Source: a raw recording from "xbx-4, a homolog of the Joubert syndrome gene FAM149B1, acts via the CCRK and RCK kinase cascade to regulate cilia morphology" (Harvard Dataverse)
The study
The authors study XBX-4, the worm homolog of the Joubert syndrome protein FAM149B1, in sensory cilia. They filmed GFP-tagged XBX-4 in amphid, phasmid and AWA cilia of live wild-type worms and of dyf-18 mutants (DYF-18 is the worm's CCRK kinase).

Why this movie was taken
It is one of many recordings collected for kymographs and particle velocities. All deposited recordings are included, also those filed as not moving or discarded; how this one was classified is not stated. It shows a wild-type tail at the phasmid cilia. Grey is XBX-4::GFP (488 nm), expressed from the xbx-4 promoter (promoter and tag order inferred from the file name). Dendrites and tissue autofluorescence may also appear. One panel, one focal plane, 512 x 512 px at 0.133 µm per pixel (about 68 µm across); 302 frames, 0.301 s apart, 0 to 90.5 s. No stimulus is recorded; age, immobilisation and body orientation are unknown. Frames are lightly smoothed, with fixed contrast and gamma 0.5, so bright spots may clip. There is no bleach correction, and no drift or focus correction was applied for this version.

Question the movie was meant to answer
Where is XBX-4::GFP in wild-type phasmid cilia, and does any of the signal move along them, and if so in which direction and how fast?

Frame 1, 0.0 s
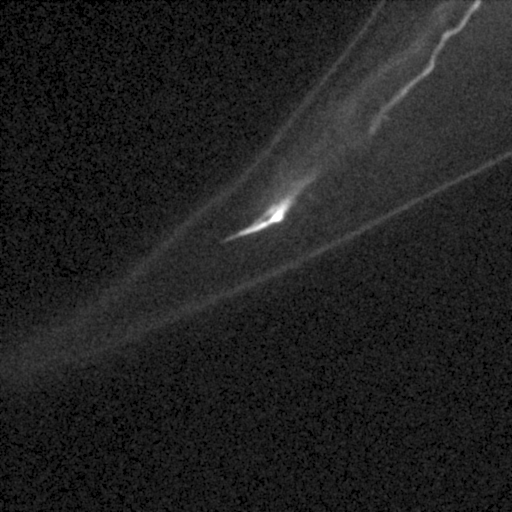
The system is a phasmid sense organ in the worm's tail, where on each side the neurons PHA and PHB each end their dendrite in one cilium. The cilium grows from a basal body, through a gated transition zone, into a microtubule axoneme. Because cilia make no protein, intraflagellar transport (IFT) supplies them: in other work on worms, kinesin-II and OSM-3 carry trains tipward at about 0.7 µm/s in the middle segment, OSM-3 alone runs faster distally, and dynein-2 brings them back. The movie asks whether XBX-4 rides such trains, diffuses, or stays anchored.

At the start, XBX-4::GFP is already inside the cilium and most concentrated near its base, probably the dendrite ending and ciliary base, although clipping there hides finer structure. From this base the signal thins over roughly 8 µm toward the tail tip, about the length of a whole phasmid cilium. A fainter strand alongside is probably the partner cilium, partly out of focus. Weak signal continues headward, probably in the dendrites. The wavy line further forward, which stops well short of the cilia, could be the lining of the gut or rectum, or another process. This steady distribution shows that XBX-4 enters cilia, but not yet how it moves.

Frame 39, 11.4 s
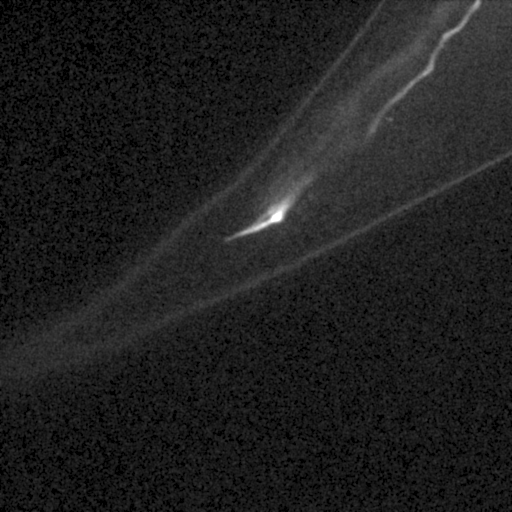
XBX-4::GFP moves along the cilium toward its tip during these 11 s, while its overall distribution stays the same: most at the ciliary base and thinning along the shaft. The clearest packet runs from about 3.4 to 6.1 µm from the base between 5.4 and 8.4 s, at about 0.9 µm/s, and the fine texture of the whole shaft drifts tipward at about 0.8 µm/s. Worm IFT markers move tipward at nearly this speed in the phasmid middle segment, 0.79 µm/s for a dynein light chain [PMC3112216], so XBX-4 is probably carried by IFT trains, although no train marker is present. Each packet adds only about 10 to 25% to the shaft signal, so most XBX-4 belongs to a continuous background that may be retained or diffusing. No movement toward the base rises above the noise.

The shaft dims by about 15% and the fainter partner strand fades with it, while the clipped base could hide a similar loss. Bleaching is the simplest explanation, with some focus change possible. The measurable tip stays within about 0.1 to 0.2 µm of its place, so the axoneme is not shortening.

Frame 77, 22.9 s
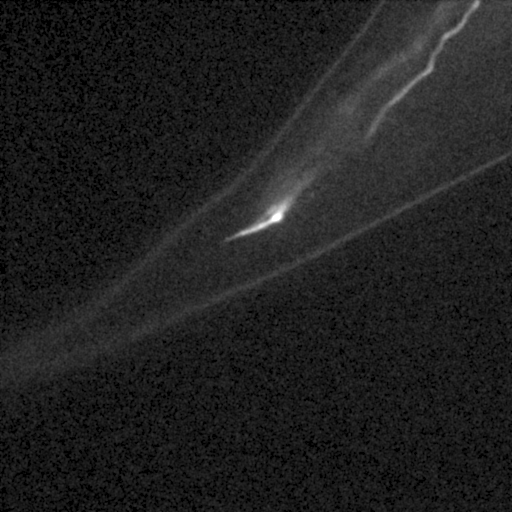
Transport continues to carry XBX-4 toward the tip, and it explains one of the two swellings now visible on the cilium shaft. The swelling near 5 µm is a packet caught in passing: it can be followed from about 2.8 µm at 20.1 s to 5.5 µm at 23.1 s, at about 0.9 µm/s, and here it raises the local signal by roughly a quarter. That fits cargo loaded on an IFT train, though no train marker confirms it. The brighter stretch about 2 to 2.5 µm out is different. It has been there since the start, just beyond a slight dip about 1 to 1.5 µm from the base, so it reflects a lasting pattern of XBX-4 along the axoneme, perhaps where the transition zone gives way to the middle segment.

The base-rich gradient is unchanged. The saturated area at the ciliary base is smaller, so signal there is falling too, probably through bleaching with some defocus. The partner strand fades gradually alongside, and a diffuse patch beside the base may be the partner's own ciliary base. The visible tip stays put, which supports a stable axoneme.

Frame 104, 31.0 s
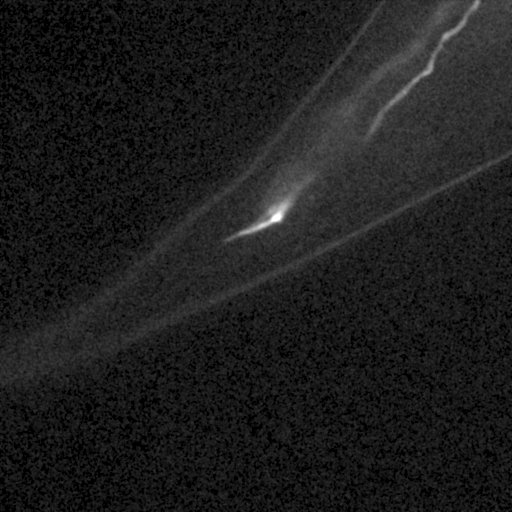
XBX-4 keeps streaming tipward over these 8 s, with the shaft texture drifting at about 1 µm/s, although no single packet stands out as clearly as the one near 23 s. The swelling then near 5 µm has gone, as expected of moving cargo, which at this speed would have left the visible cilium within a few seconds or been shared out near the tip. The stretch about 2 µm from the base remains the brightest part of the shaft, so the pattern there is lasting. The cilium therefore shows both a stationary distribution of XBX-4 and a smaller moving fraction.

At the ciliary base, the saturated area is about as large as before and is angular again, with a corner toward the dendrite. The rounder shape at 22.9 s was thus probably partly noise or focus. The base pool and visible tip hold their places, consistent with a stable cilium whose XBX-4 is supplied and lost in near balance, apart from bleaching.

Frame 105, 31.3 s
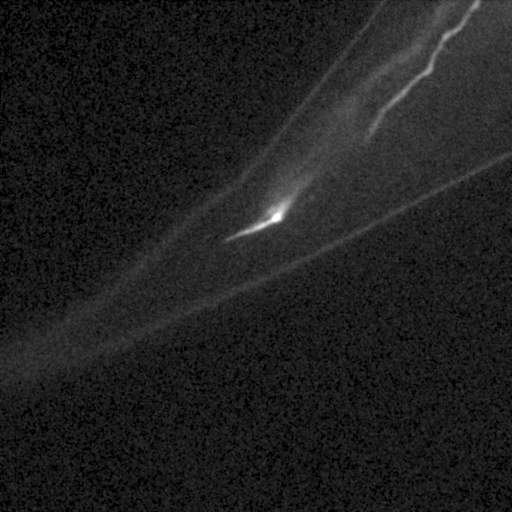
XBX-4 shows no resolvable redistribution in this 0.3 s step: it stays concentrated at the ciliary base and thins toward a tip that holds its place. That is expected even while transport is running, because a packet moving tipward at 0.8 to 1 µm/s advances only about 0.2 to 0.3 µm between two frames, close to the optical blur and noise of a continuous shaft. The step therefore neither adds to nor weakens the evidence for tipward transport from the preceding seconds.

The comparison shows how much apparent change comes from noise or slight defocus. The clipped base goes from elongated to rounder within one frame, and faint unevenness along the shaft changes by about a tenth, no more than it usually varies between frames. The changing outline of the base thus says little about XBX-4 loss.

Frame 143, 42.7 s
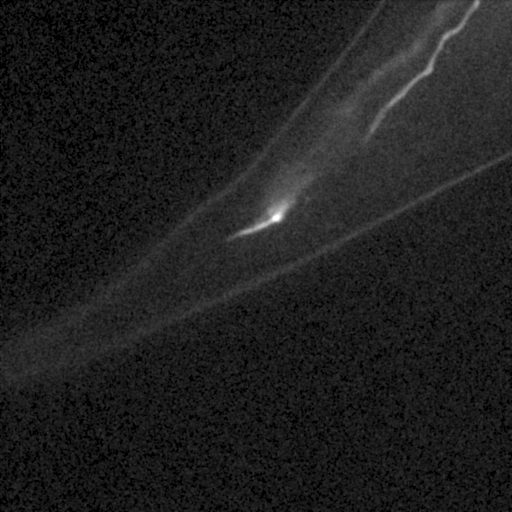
XBX-4 is again caught on its way to the tip: the brighter stretch near 4.5 µm is a packet that runs from about 2.8 µm at 40.0 s to 5.5 µm at 44.5 s, at about 0.6 µm/s. It is not a fixed pool or a bend in the cilium. This packet is slower than the 0.9 µm/s seen earlier, as might happen if trains differ in motor composition or pause, but one weak track cannot show which. The speeds remain within reach of kinesin-driven IFT; kinesin-II working without OSM-3 moves trains at about 0.55 µm/s in other worm work [PMC3112216].

The visible signal falls meanwhile. The saturated core at the base shrinks by nearly half and the shaft drops from about 76 to 60% of its starting brightness. The headward streak, probably dendrite, blurs into haze, which points to focus change added to bleaching. Beyond about 5.5 µm the signal drops to a faint tail, and the measurable tip lies about 0.4 µm closer to the base. Weak distal signal falling below detection explains that better than axoneme shortening.

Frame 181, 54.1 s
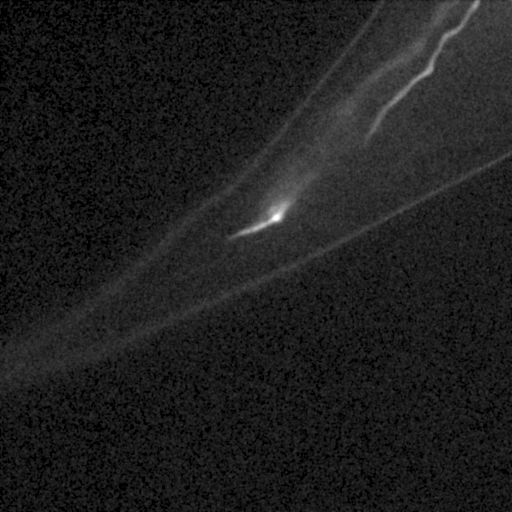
Tipward movement of XBX-4 stays clear in these 11 s, with the shaft texture drifting at about 0.8 µm/s. One packet can be followed from about 3.6 µm at 45.4 s to 6.3 µm at 48.1 s, at about 1 µm/s. The bright stretch near 4.5 µm at 42.7 s has gone because that packet has moved on, leaving a more even shaft. The slight brightening about 3 µm from the base is visible in this frame alone and need not be cargo.

The gradient and tip otherwise hold. The shaft barely dims over this interval, and the headward signal fades and then recovers together with the ciliary base. The haze resolves again into a short, sharper streak running into the base, probably the dendrite ending, with a fainter patch beside it that fits the partner's ciliary base. Simultaneous recovery of base and streak supports a passing focus change as part of the earlier dimming. XBX-4 newly delivered from the dendrite is less likely to act on both at once.

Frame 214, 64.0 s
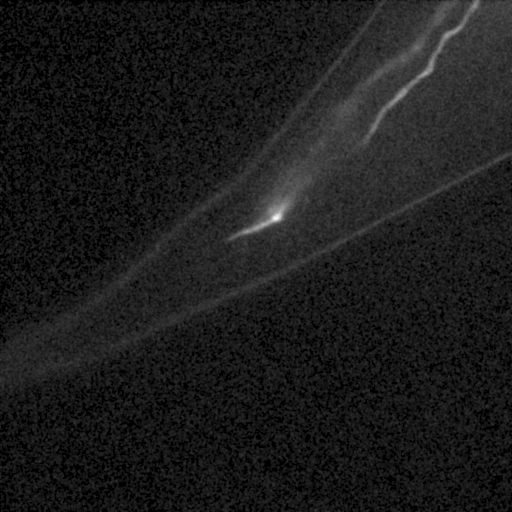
XBX-4 holds its base-rich arrangement over these 10 s, but its tipward movement is harder to detect than before. No single packet clears the noise, and the tipward drift of the shaft texture falls below it. A weak drift toward the base at about 1.3 µm/s appears instead. That is the speed of dynein-driven return transport in phasmid cilia in other work [PMC3112216], so XBX-4 may also be carried back, but the evidence is marginal and confined to this stretch.

The faint brightening about 4.5 µm from the base is no larger than the usual variation between frames, so it does not mark a fixed pool or bend there. The base no longer saturates, and the shaft has fallen to about half its starting brightness. The streak entering the base from the dendrite has softened into haze, merging with the partner's probable base. Bleaching with a renewed focus change explains this better than XBX-4 leaving. The visible tip stays within about 0.2 µm of its place, so the cilium shows no sign of shortening.

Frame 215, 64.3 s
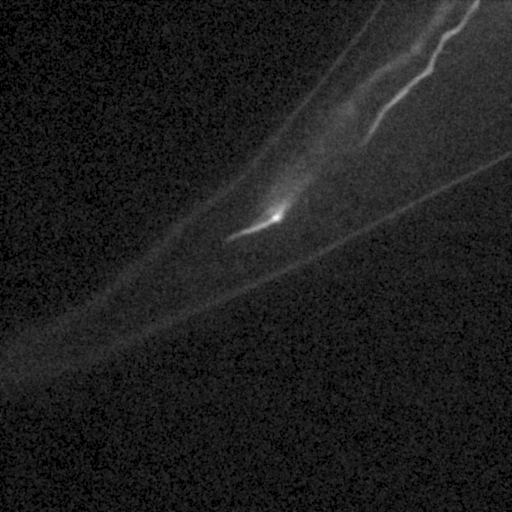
XBX-4 does not measurably redistribute in this 0.3 s step: it stays most concentrated at the ciliary base and thins toward a tip that holds its place. A packet at the 0.8 to 1 µm/s seen earlier would advance only about 0.2 to 0.3 µm, so this interval cannot separate transported from anchored XBX-4.

The faint brightening about 4.5 µm from the base flattens into an almost even shaft. Its change is within the noise between single frames and too quick for a packet to have cleared the stretch, so it needs no biological explanation. The streak entering the base from the dendrite looks slightly clearer, but one frame is no evidence of XBX-4 delivery.

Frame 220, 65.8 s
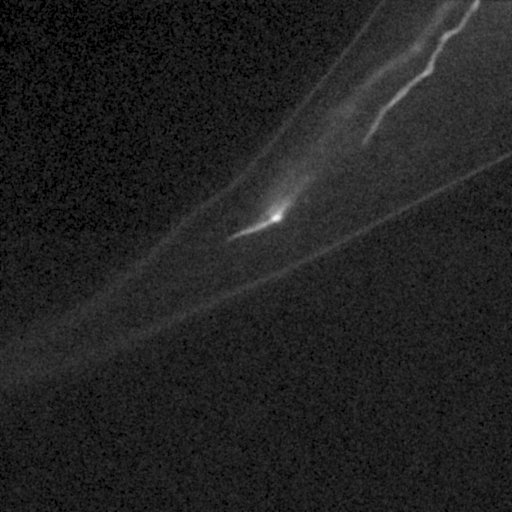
XBX-4 stays concentrated at the ciliary base and thins along the shaft over these 1.5 s, so its overall distribution is unchanged. A packet at about 0.8 µm/s would cover roughly 1.2 µm in this time, enough to notice if it carried a bright, isolated load. No such spot advances or returns. The packets seen earlier raised the shaft signal by only about 10 to 25%, and it takes several seconds to tell one from noise, so ordinary traffic would pass unseen in an interval this short. The absence of a spot therefore does not show that transport has stopped.

The base core is no brighter than before, so no refilling of the base pool is visible. The tip ends about 0.1 µm nearer the base, within its variation between neighbouring frames, while a raised background weakens contrast there. The axoneme has not measurably shortened.

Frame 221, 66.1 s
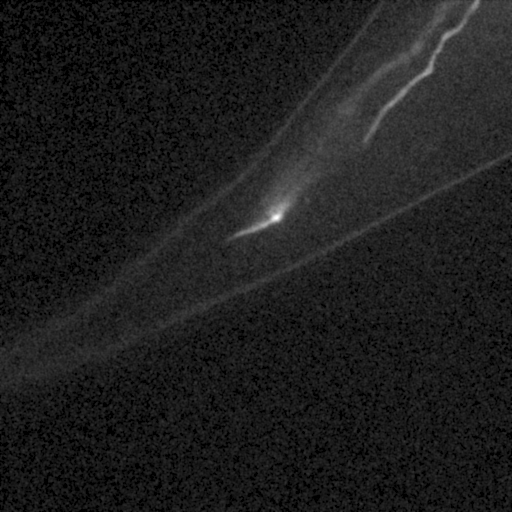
XBX-4 does not measurably redistribute in this 0.3 s step: it stays concentrated at the ciliary base and thins along an almost even shaft, with no spot displaced toward the tip or back. A packet could have advanced only about 0.2 to 0.3 µm, so this interval again cannot separate transported from anchored XBX-4.

The faint distal tail ends within about 0.1 µm of its previous position, and slightly more contrast there is no sign of axoneme growth or of XBX-4 arriving. Small changes in the sharpness of the streak entering the base, probably the dendrite ending, are also no larger than single-frame noise allows. They are not evidence that XBX-4 has left the dendrite.

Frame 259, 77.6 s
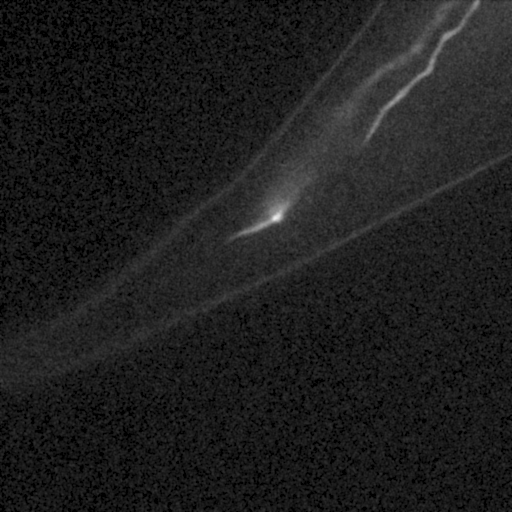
XBX-4 transport toward the tip is clear again in these 11.5 s. One packet runs from about 3.8 µm at 68.8 s to 6.4 µm at 72.1 s, at about 0.7 to 0.8 µm/s, and the shaft texture as a whole drifts tipward at a similar speed, with none toward the base above the noise. The packet continues into the distal shaft without visibly speeding up to the 1.2 µm/s known for OSM-3-driven distal transport in phasmids [PMC3112216], although the distal signal is faint.

The gradient from ciliary base to tip is preserved. The base no longer saturates, and the shaft falls from about 47 to 39% of its starting brightness, with the distal part losing at least as much. Continued bleaching explains this most simply, and the XBX-4 that keeps moving in does not restore the signal. The cilium and the nearby body outline hold still within measurement noise, so tail movement does not account for the moving texture. No change in cilium length is evident.

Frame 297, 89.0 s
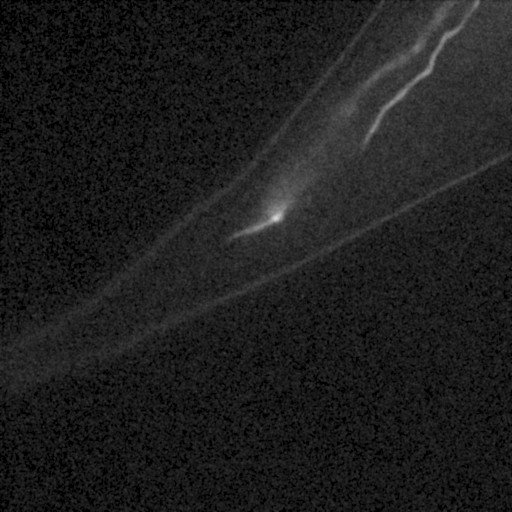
XBX-4 is still moving tipward near the end of the recording: over these 11 s the shaft texture drifts toward the tip at about 0.8 µm/s, and a faint streak between about 78 and 82 s probably marks one packet. The ciliary base nevertheless dims from about 68 to 55% of its starting brightness and the shaft from 39 to 32%. A joint decline while supply continues fits bleaching plus slight defocus better than XBX-4 moving from one compartment to the other.

The shaft is faintly uneven, slightly brighter about 3 µm from the base, which is too weak in one frame to identify as cargo.

The two sides of the tail outline have crept apart by a few tenths of a micrometre each since the start, most toward the tail tip, while the lines headward of the cilium have sharpened. The focal plane is probably drifting slowly through the tail, away from the cilium. A narrow blank strip at the field edge near 83 s hints that the recording was already aligned, so the cilium's stillness may be partly imposed.

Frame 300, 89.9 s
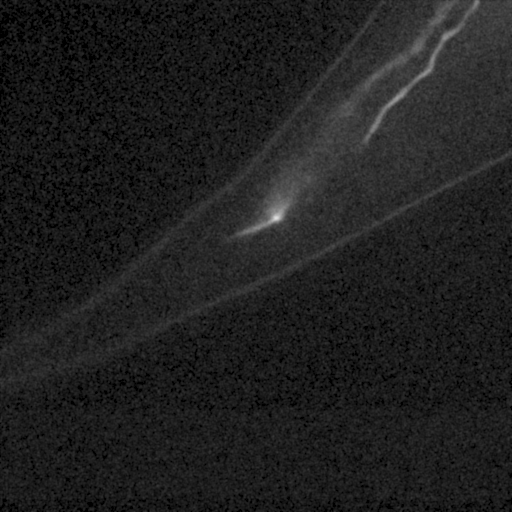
XBX-4 stays concentrated at the ciliary base and thins along the shaft, with no resolvable transport over these 0.9 s. A packet moving at about 0.8 µm/s would advance about 0.7 µm, but no spot shifts that far toward the tip or back. With the signal now at about a third of its starting level, cargo adding only 10 to 25% would not stand out in three frames, so the continued transport seen over the preceding seconds is not contradicted.

The cilium does not move: its shaft stays within a few hundredths of a micrometre from side to side, and the tail outline beside it changes no more than noise. The faint tip lies close to the detection limit and looks shorter for that reason, rather than through axoneme shortening. The rounder, crisper base is likewise no evidence of new XBX-4 arriving.

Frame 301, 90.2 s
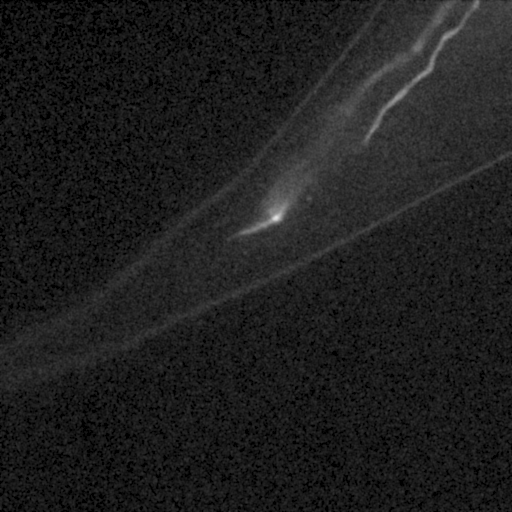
XBX-4 stays concentrated at the ciliary base and thins along the shaft in this 0.3 s step, with no resolvable transport. The cilium and the tail around it hold still within measurement noise, so no body movement needs to be invoked.

Brightness that looked greatest about 3 µm from the base now looks slightly stronger near 2 and 5 µm. These changes are about a tenth of the local signal, within what a single dim frame varies by chance, and much too fast to be the transport seen over longer stretches. The faint tip is likewise at the detection limit, so its apparent position says nothing about axoneme growth.

A dim spot about 5 µm headward, beside the dendrite, stands out more in this frame than in its neighbours. It has recurred at nearly the same place since early in the recording, so it is probably a stationary granule or other tissue feature. It lies outside the cilium and says nothing about ciliary XBX-4 movement.

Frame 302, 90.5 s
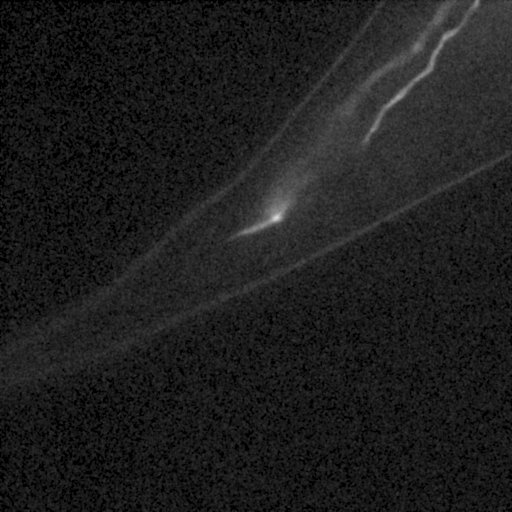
XBX-4 ends the recording with the distribution it began with, concentrated at the ciliary base and thinning along the shaft, and this last 0.3 s shows no resolvable change. The base, the visible tip and the tail outline hold their places within noise. The merging of faint bright stretches and the softer dendrite streak are single-frame fluctuations, not cargo movement. The dim headward spot fades back to about its usual level.

Taken together, the frames of the whole recording show two behaviours. Most XBX-4 forms a stable, base-rich distribution in a cilium of constant length, fading mainly through bleaching with some focus drift. A smaller fraction moves tipward at about 0.8 µm/s, in packets that add about 10 to 25% to the local signal and can be followed for 2 to 3 µm. That speed matches anterograde IFT in the phasmid middle segment, 0.79 µm/s [PMC3112216], so XBX-4 is probably IFT cargo or bound to trains. Return movement toward the base is not established: it appeared only marginally, between about 54 and 64 s, and weak or sparse traffic would be missed.

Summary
Phasmid neurons sense the environment through cilia at their dendrite endings. In other worm studies, IFT motors supply and clear these cilia through the gated base. XBX-4::GFP is already present along one cilium at 0 s, strongest at the probable ciliary base and thinning over about 8 µm toward the tip. Weaker signal continues headward, probably in dendrites. A fainter strand beside the cilium is probably its partner.

A small part of the XBX-4 moves along the shaft toward the tip through most of the recording, at about 0.8 µm/s, over a much larger steady background. The shaft falls to about a third of its starting brightness by 89 s and the base to at most 55%, while the base-rich gradient survives to 90.5 s. The visible tip retreats gradually by about 0.6 µm, in proportion to the fading, so the axoneme probably does not shorten. The tail does not flex measurably. Its two outlines creep apart by a few tenths of a micrometre while the headward lines sharpen, so focus probably drifts slowly. XBX-4 thus keeps a stable distribution while some of it is transported.

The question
The movie answers location clearly, tipward movement fairly clearly, and return movement not at all. XBX-4::GFP occupies the ciliary base and the shaft, with most at the base. Base and transition zone cannot be separated without a marker, and clipping hides early detail.

XBX-4 moves tipward at about 0.8 µm/s (0.7 to 0.9 over the whole recording). Five packets can be followed for 2 to 3 µm: from 5.4 to 8.4, 20.1 to 23.1, 40.0 to 44.5, 45.4 to 48.1 and 68.8 to 72.1 s, at about 0.6 to 1.0 µm/s. They add only about 10 to 25% to the local signal, which is why pairs of frames miss them. The swellings near 5 µm at 22.9 s and near 4.5 µm at 42.7 s are two of them. A stationary line headward of the cilium shows no such drift, which argues against image motion as the cause. The speed matches anterograde IFT in the phasmid middle segment, 0.79 µm/s [PMC3112216], but only a co-labelled IFT protein would prove that XBX-4 rides trains. A weak drift toward the base at about 1.3 µm/s, between 54 and 64 s only, is too marginal to count as return transport.

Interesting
First, transport continues yet the base and shaft fade together without visible recovery. The moving fraction may be too small to replace bleached XBX-4, or illumination may bleach the supply as well. Confidence is moderate that supply does not keep up, and low on the reason, because focus also changes. Bleaching only the shaft or only the base and measuring recovery would separate these.

Second, XBX-4 has a lasting dip about 1 to 1.5 µm from the base and a maximum near 2 µm. The dip could be the transition zone, which in other phasmid work ends about 1 µm from the base [PMC11043347], followed by a richer middle segment. Confidence in the pattern is good, but low in its identity. A transition zone marker would test it.

Third, the probable partner strand fades gradually, somewhat faster than the main cilium, and is no longer distinct from haze by about 65 s. PHA and PHB could differ in XBX-4 level or retention, but one cilium leaving focus is more likely, and confidence in a real difference is very low. Cell-specific markers and volumetric imaging of both cilia would decide.

